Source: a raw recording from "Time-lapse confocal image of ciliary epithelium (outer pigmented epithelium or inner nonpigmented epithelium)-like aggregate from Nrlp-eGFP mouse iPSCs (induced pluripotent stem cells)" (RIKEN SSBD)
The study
Mouse iPS cells were grown in 3D into optic cup-like aggregates or, with a GSK-3beta inhibitor from day 7, into two-layered ciliary epithelium-like tissue (pigmented plus nonpigmented layer). Dye transfer between the layers was tested with Lucifer yellow, which crosses gap junctions.

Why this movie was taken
It is the single recording of the ciliary epithelium-like tissue; an optic cup-like aggregate is the control. The living tissue (past day 10) lies between a glass dish and a membrane filter, pigmented layer against the filter; dye is dripped on the filter's back, at an unknown time. Panels 1-8, in reading order, are depths of one 320 µm field, 3.65 µm apart (26 µm span); panel 1 is inferred to be nearest the glass (nonpigmented side), panel 8 nearest the filter. Layer boundaries are unknown. Green, whitening when brightest, is 488 nm-excited fluorescence, taken to be Lucifer yellow; eGFP or autofluorescence would share it. Panel 9 (grey) is depth-averaged, brightened transmitted light. 12 frames, 66.8 s apart, 0 to 735 s; 20x, 0.83 µm/pixel. One fixed display scale, gamma 0.4 (lifts dim signal); the brightest signal can saturate the detector. Drift of tissue or focus is uncorrected, so a panel does not follow the same cells and brightness changes are not dye movement alone.

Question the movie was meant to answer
Does Lucifer yellow applied from the pigmented side reach the nonpigmented layer, and how does fluorescence at each depth behave over about 12 minutes?

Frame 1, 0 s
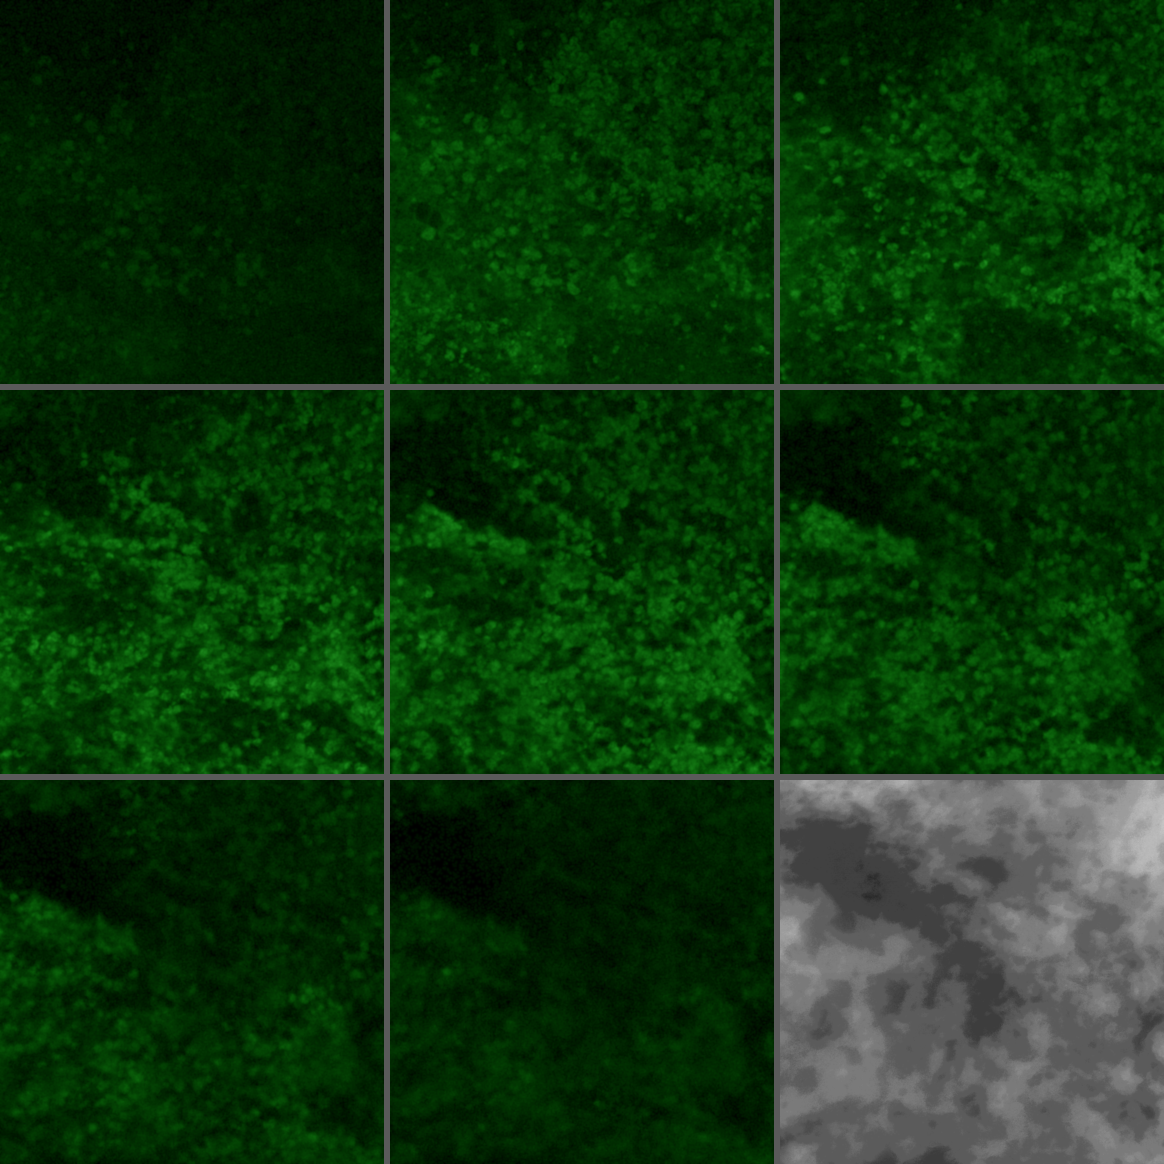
The ciliary epithelium is a secretory bilayer whose pigmented and nonpigmented cells meet apex to apex. In the eye, pigmented cells take up ions from the stroma, gap junctions pass them to nonpigmented cells, and these export them with water as aqueous humour; Lucifer yellow loaded into a pigmented cell does cross to its nonpigmented partner in porcine couplets (PMC10051954). Tight junctions between nonpigmented cells restrict leakage around them (PMC9865367). This experiment asks whether the iPS-derived tissue has built the same route. Lucifer yellow crosses intact membranes poorly, so it must first enter pigmented cells, perhaps through damaged membrane, open hemichannels or endocytosis; it could also seep between cells.

At this first time point the tissue already carries weak, cell-sized fluorescence, clearest in the middle depths (panels 2-6) and faint at both ends. There is no gradient falling away from the filter, but scattering and melanin probably dim the deepest planes, and the depths are scanned in turn, about 8 s apart, so planes scanned early would look emptier if dye is already arriving. A patch that stays dark in panels 5-8 roughly overlaps a light-blocking area in transmitted light, consistent with dense pigment, though a dye-poor fold is possible. The signal may be early dye, eGFP (an Nrl reporter, normally marking rods) or autofluorescence, so this frame is neither a proven dye-free baseline nor evidence of transfer.

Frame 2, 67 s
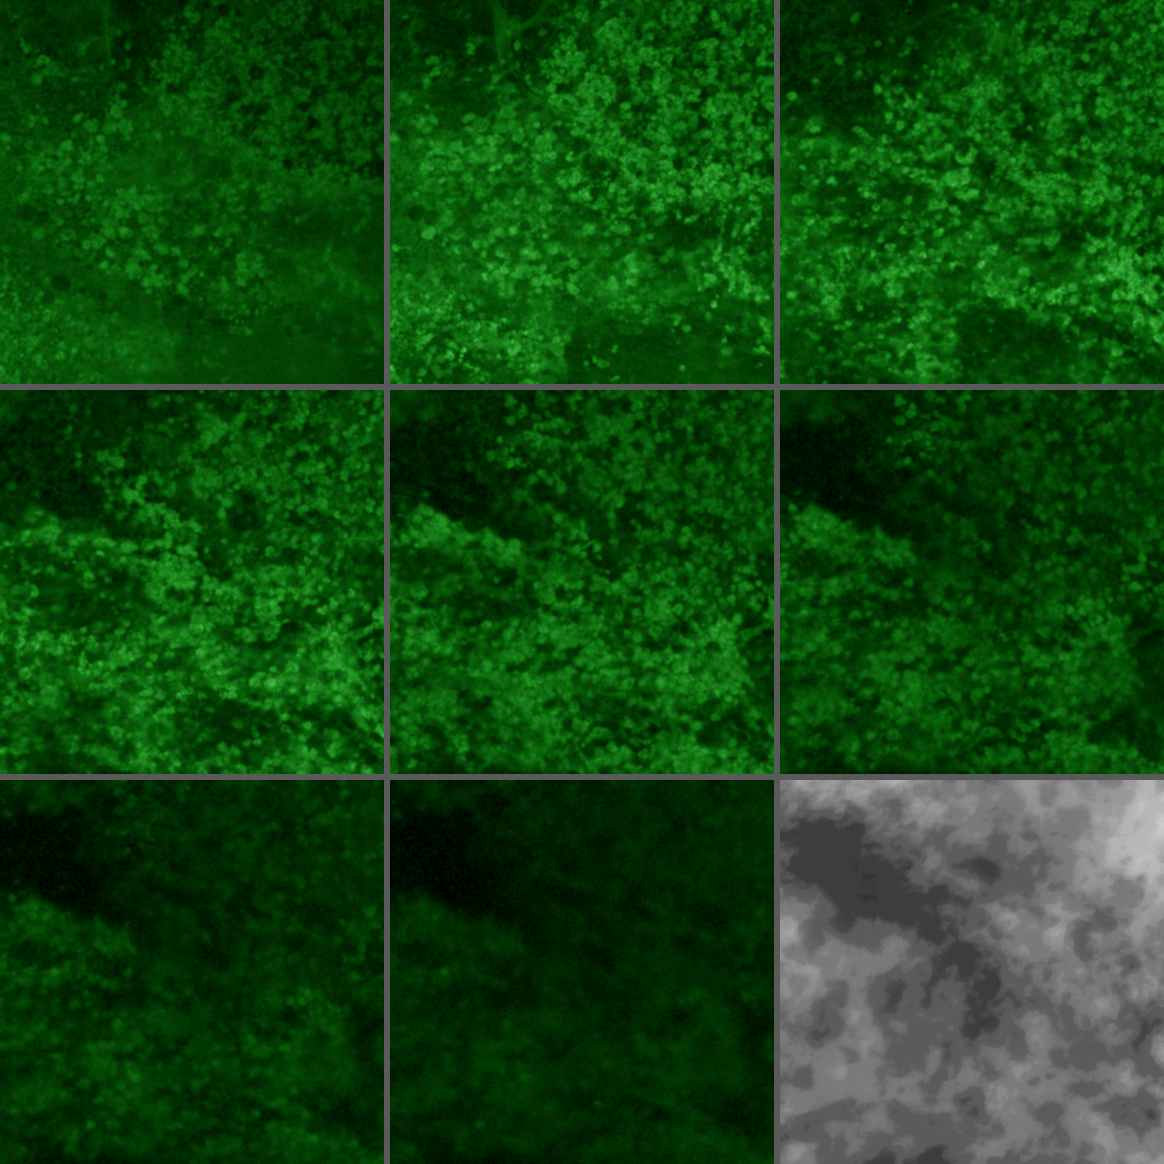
Cells through the whole imaged depth gain fluorescence within about a minute, most likely because Lucifer yellow is entering them. After allowing for the display's compression, panel 1 rises about ninefold from almost nothing, panel 2 about fourfold, panels 3-5 about three- to twofold, and even panels 6-8 by about 1.2- to 1.4-fold. Many clusters and dark gaps keep their positions, so refocusing is unlikely to explain most of the rise, and new eGFP should not appear this fast across so many cells.

The steep fall in gain from panel 1 to panel 8 need not mean that dye favours the glass side. Depths are scanned one after another, apparently from panel 1, so if filling began only seconds before the recording, panel 1 was caught emptiest and deeper planes had already had up to a minute more. Cells near the filter may also fill less, or be hidden by pigment.

Cell bodies brighten more than the gaps beside them, which suggests dye inside cells, while haze between cells in panel 1 fits seepage or out-of-focus light. Gap-junctional spread over some 26 µm in a minute is plausible, but so is leakage between or around cells. Arrival is supported; the direction and the route are not.

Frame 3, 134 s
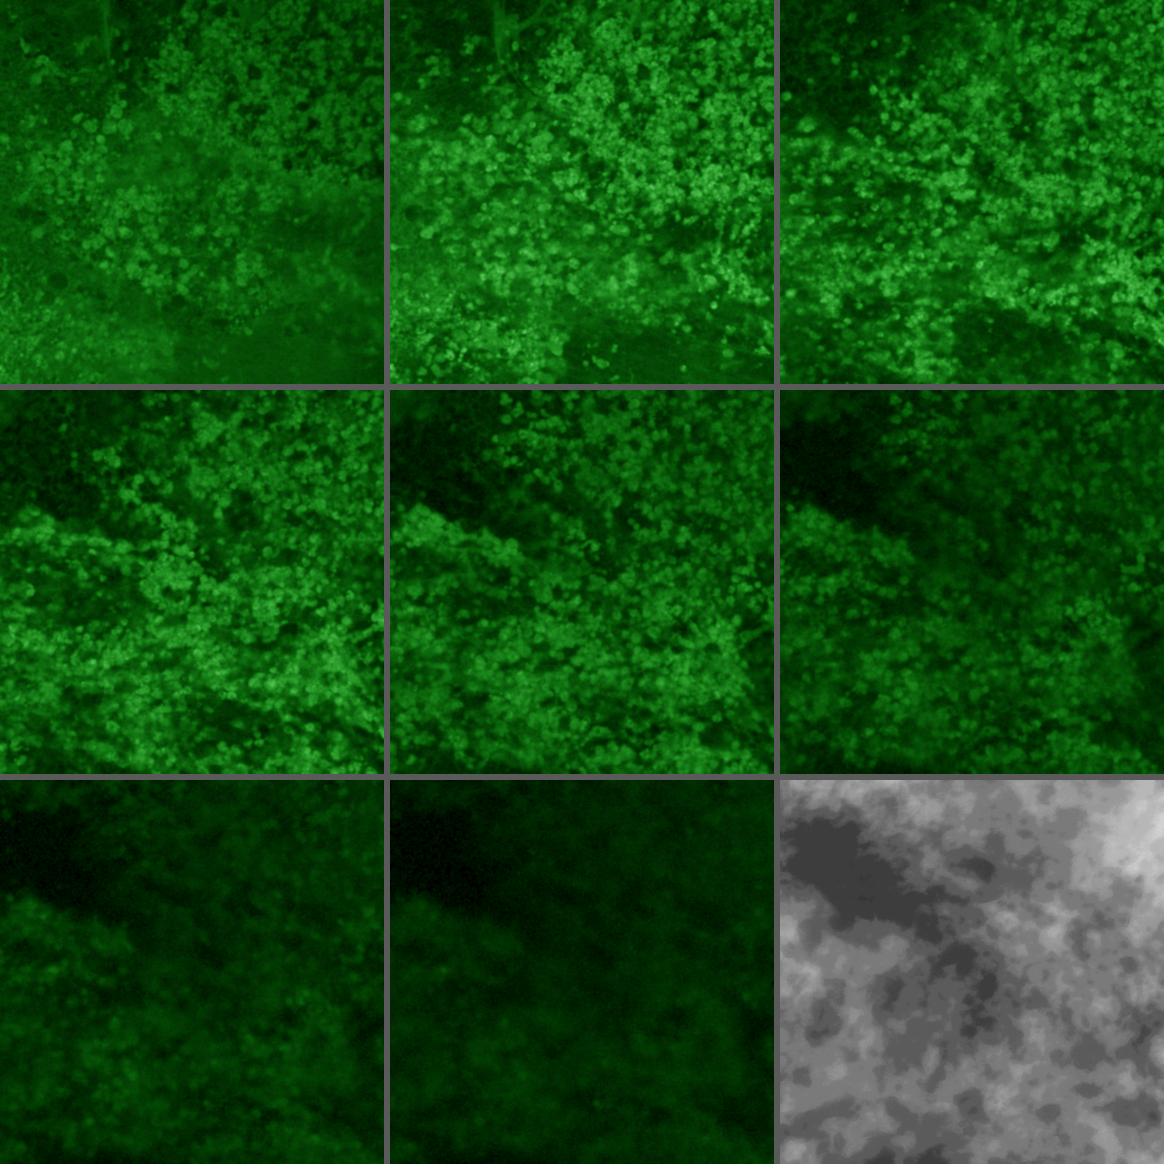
Cells on the presumed nonpigmented side are still gaining fluorescence, probably because more Lucifer yellow is reaching them. Panel 1 rises by over half, panels 2-3 by about 40%, panel 4 by 30% and panel 5 by 18%, while panels 6-8 stay level. The absolute step in panels 1-2 is little more than half of the first, so filling is already slowing. The same cells and clusters brighten in place and no sharp front crosses the sheet, yet the gain is uneven: about 1.9-fold at one corner of panel 1 and 1.45-fold at the opposite one. That is more than the few seconds of scanning within one plane should give, so one side of the sheet may have started filling before the other.

In panels 2-3 cell bodies draw further ahead of the gaps, which favours dye inside cells. In panel 1 the haze rises with the cells, so seepage between cells or around the tissue remains possible.

I earlier suggested pigment could hide filling near the filter, but steady absorption should only scale a rise down, and panels 6-8 no longer rise at all. Those cells may have filled already, been bypassed, or be too close to background to read. Gap-junctional transfer remains plausible but unproven.

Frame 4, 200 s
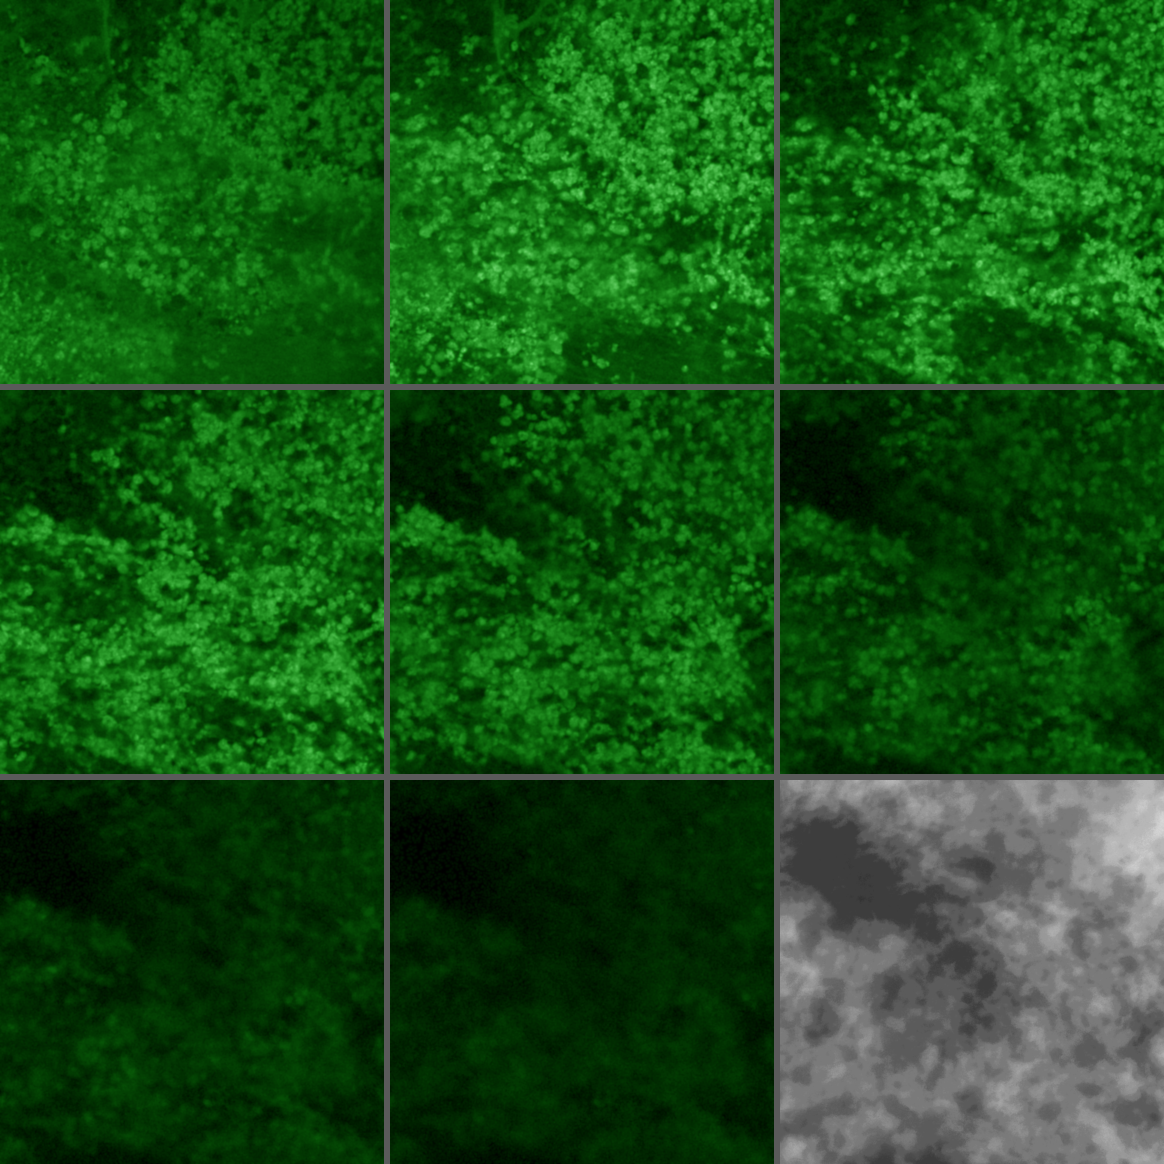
Cells through the nonpigmented side and middle depths are still filling, but more slowly, as expected if the dye supply and the cells are approaching balance. Panels 1-4 all gain a similar 17-20%, and panel 5 about 6%; in panel 1 the absolute step is roughly half of the previous one. Because four neighbouring depths rise in proportion, filling here does not favour the cells nearest the glass. The brightening again falls on cell bodies already lit, while dark gaps gain little in panels 2-3, so dye is probably accumulating inside the same cells rather than recruiting new ones.

Panels 6-8 dim by 5-8%. Dye leaving those cells for the glass side could do this, but so could bleaching or a slight focus drift toward the filter. Drift alone fits panels 3-4 poorly, because each has a dimmer plane beyond it, yet both brighten. Continued dye arrival therefore remains the better reading for panels 1-4; the deep dimming is not evidence of transfer, and the route remains unresolved.

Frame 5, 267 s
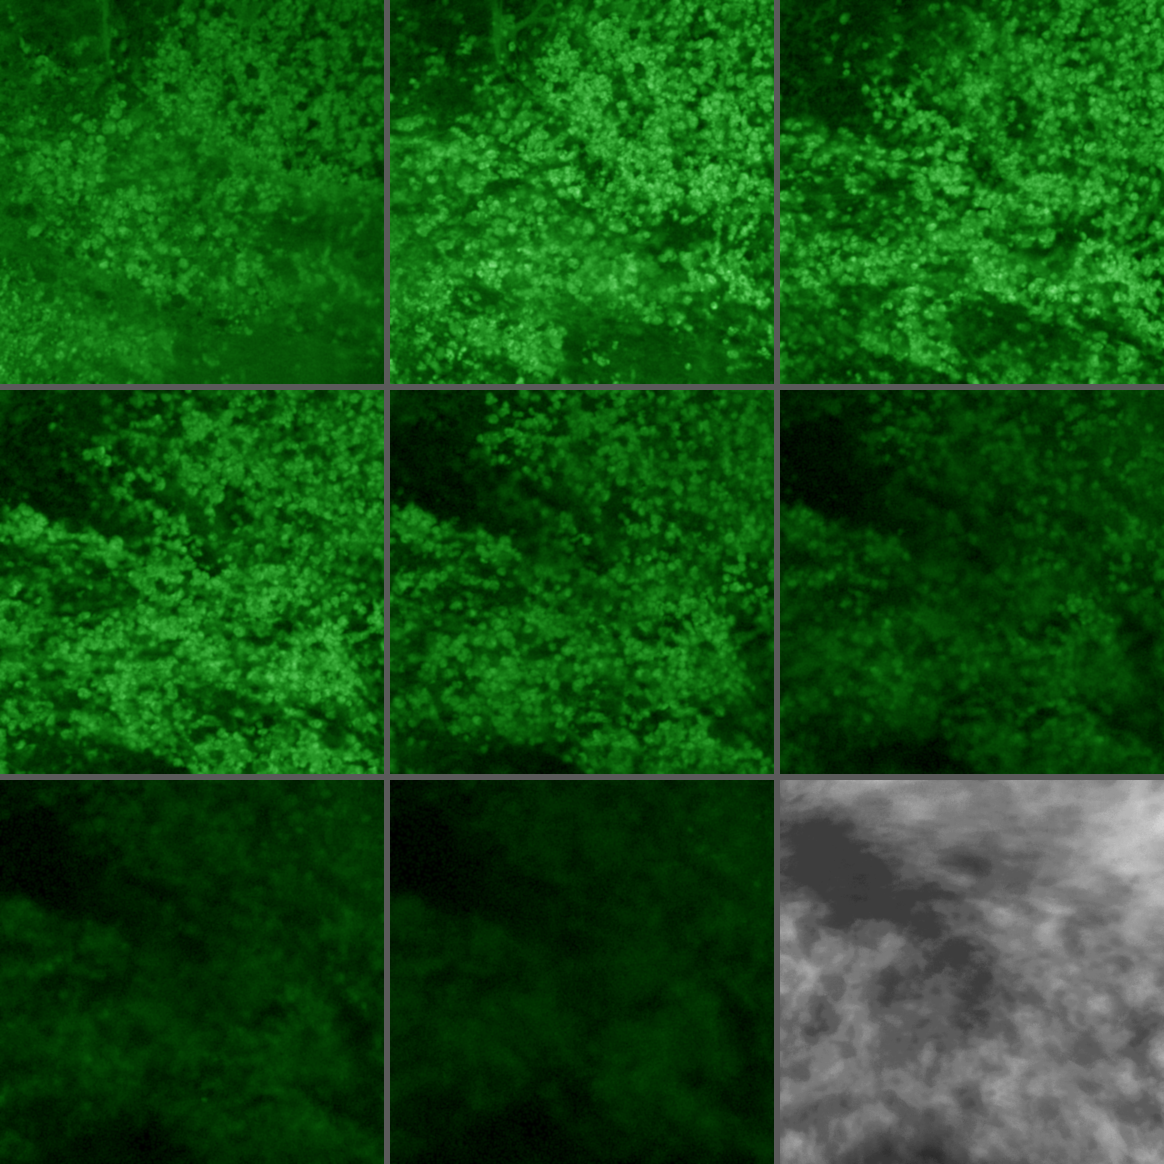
The tissue itself shifts in this interval, while cells on the presumed nonpigmented side go on filling at about the pace of the interval before. Panel 1 gains about 14% with its cells almost exactly in place, so that rise is real dye entry; panels 2-4 gain 7-11%, though sideways movement makes these less certain. Dye supply and loss have therefore not yet come into balance nearest the glass.

In panels 5-8, and at the edge of panel 4, a dark zone enlarges along the field margin opposite the original dark patch, and a light-blocking area grows there in transmitted light. Pigment-dense tissue has probably slid or folded into the light path, since new melanin would not form in a minute. Displacement grows with depth, from under a micrometre in panel 1 to about 10 µm in parts of panel 5, and part of the transmitted image is streaked. The cells nearest the glass were held still while deeper cells slid past them, or the tissue moved while successive depths were being scanned. The dimming in panels 5-8 therefore need not mean that dye is leaving those cells, and the route to the nonpigmented side remains unresolved.

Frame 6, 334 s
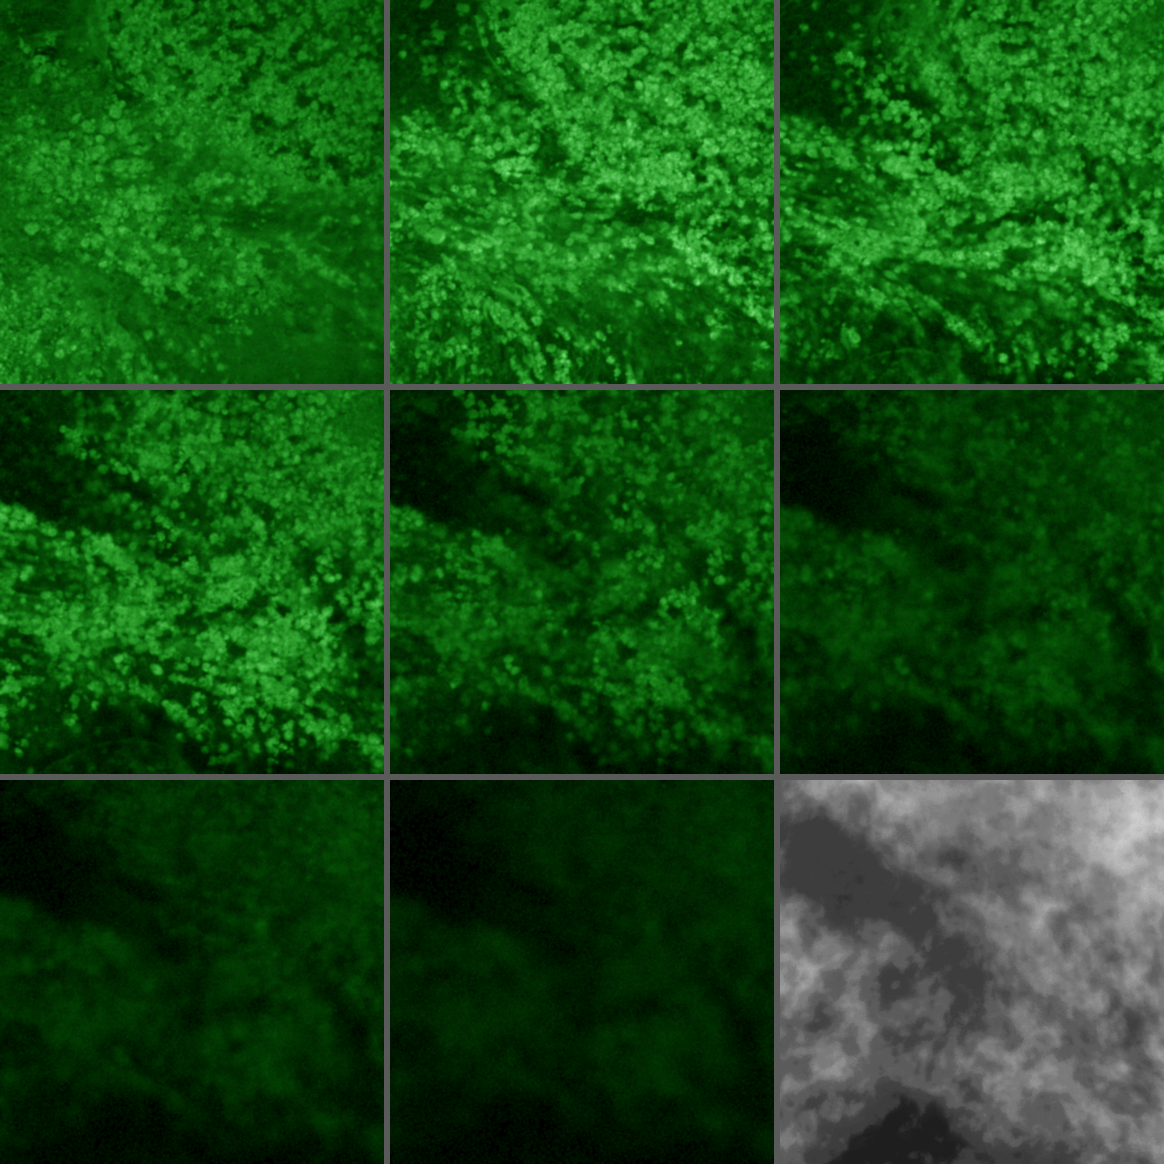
The tissue is still deforming, and this movement now outweighs most of the dye entry that can be read. Along the margin where pigment-dense tissue appeared to slide in, the light-blocking area becomes much larger and darker, and the matching dark zone now reaches panels 3-4. Cells beside it in panels 2-3, previously in patches, now lie in curved rows, as if the sheet were being bent or stretched there. Deeper cells on one side slide some 10-20 µm, while parts of panel 1 stay within about 2 µm, so the tissue is shearing rather than merely going out of focus. A fold being pressed between glass and filter is a likely cause; active contraction or distortion during the scan is also possible.

Panel 1 brightens by about 20% and shows more crowded cells, whereas panels 5-8 lose 19-28%. In places panels 3-5 now carry cells from one plane nearer the filter, so tissue has also moved toward the glass, or focus toward the filter. Panel 1's gain therefore need not be new dye, and the deep loss need not be dye leaving. Cells on the presumed nonpigmented side remain filled, but this interval cannot distinguish gap-junctional transfer from leakage.

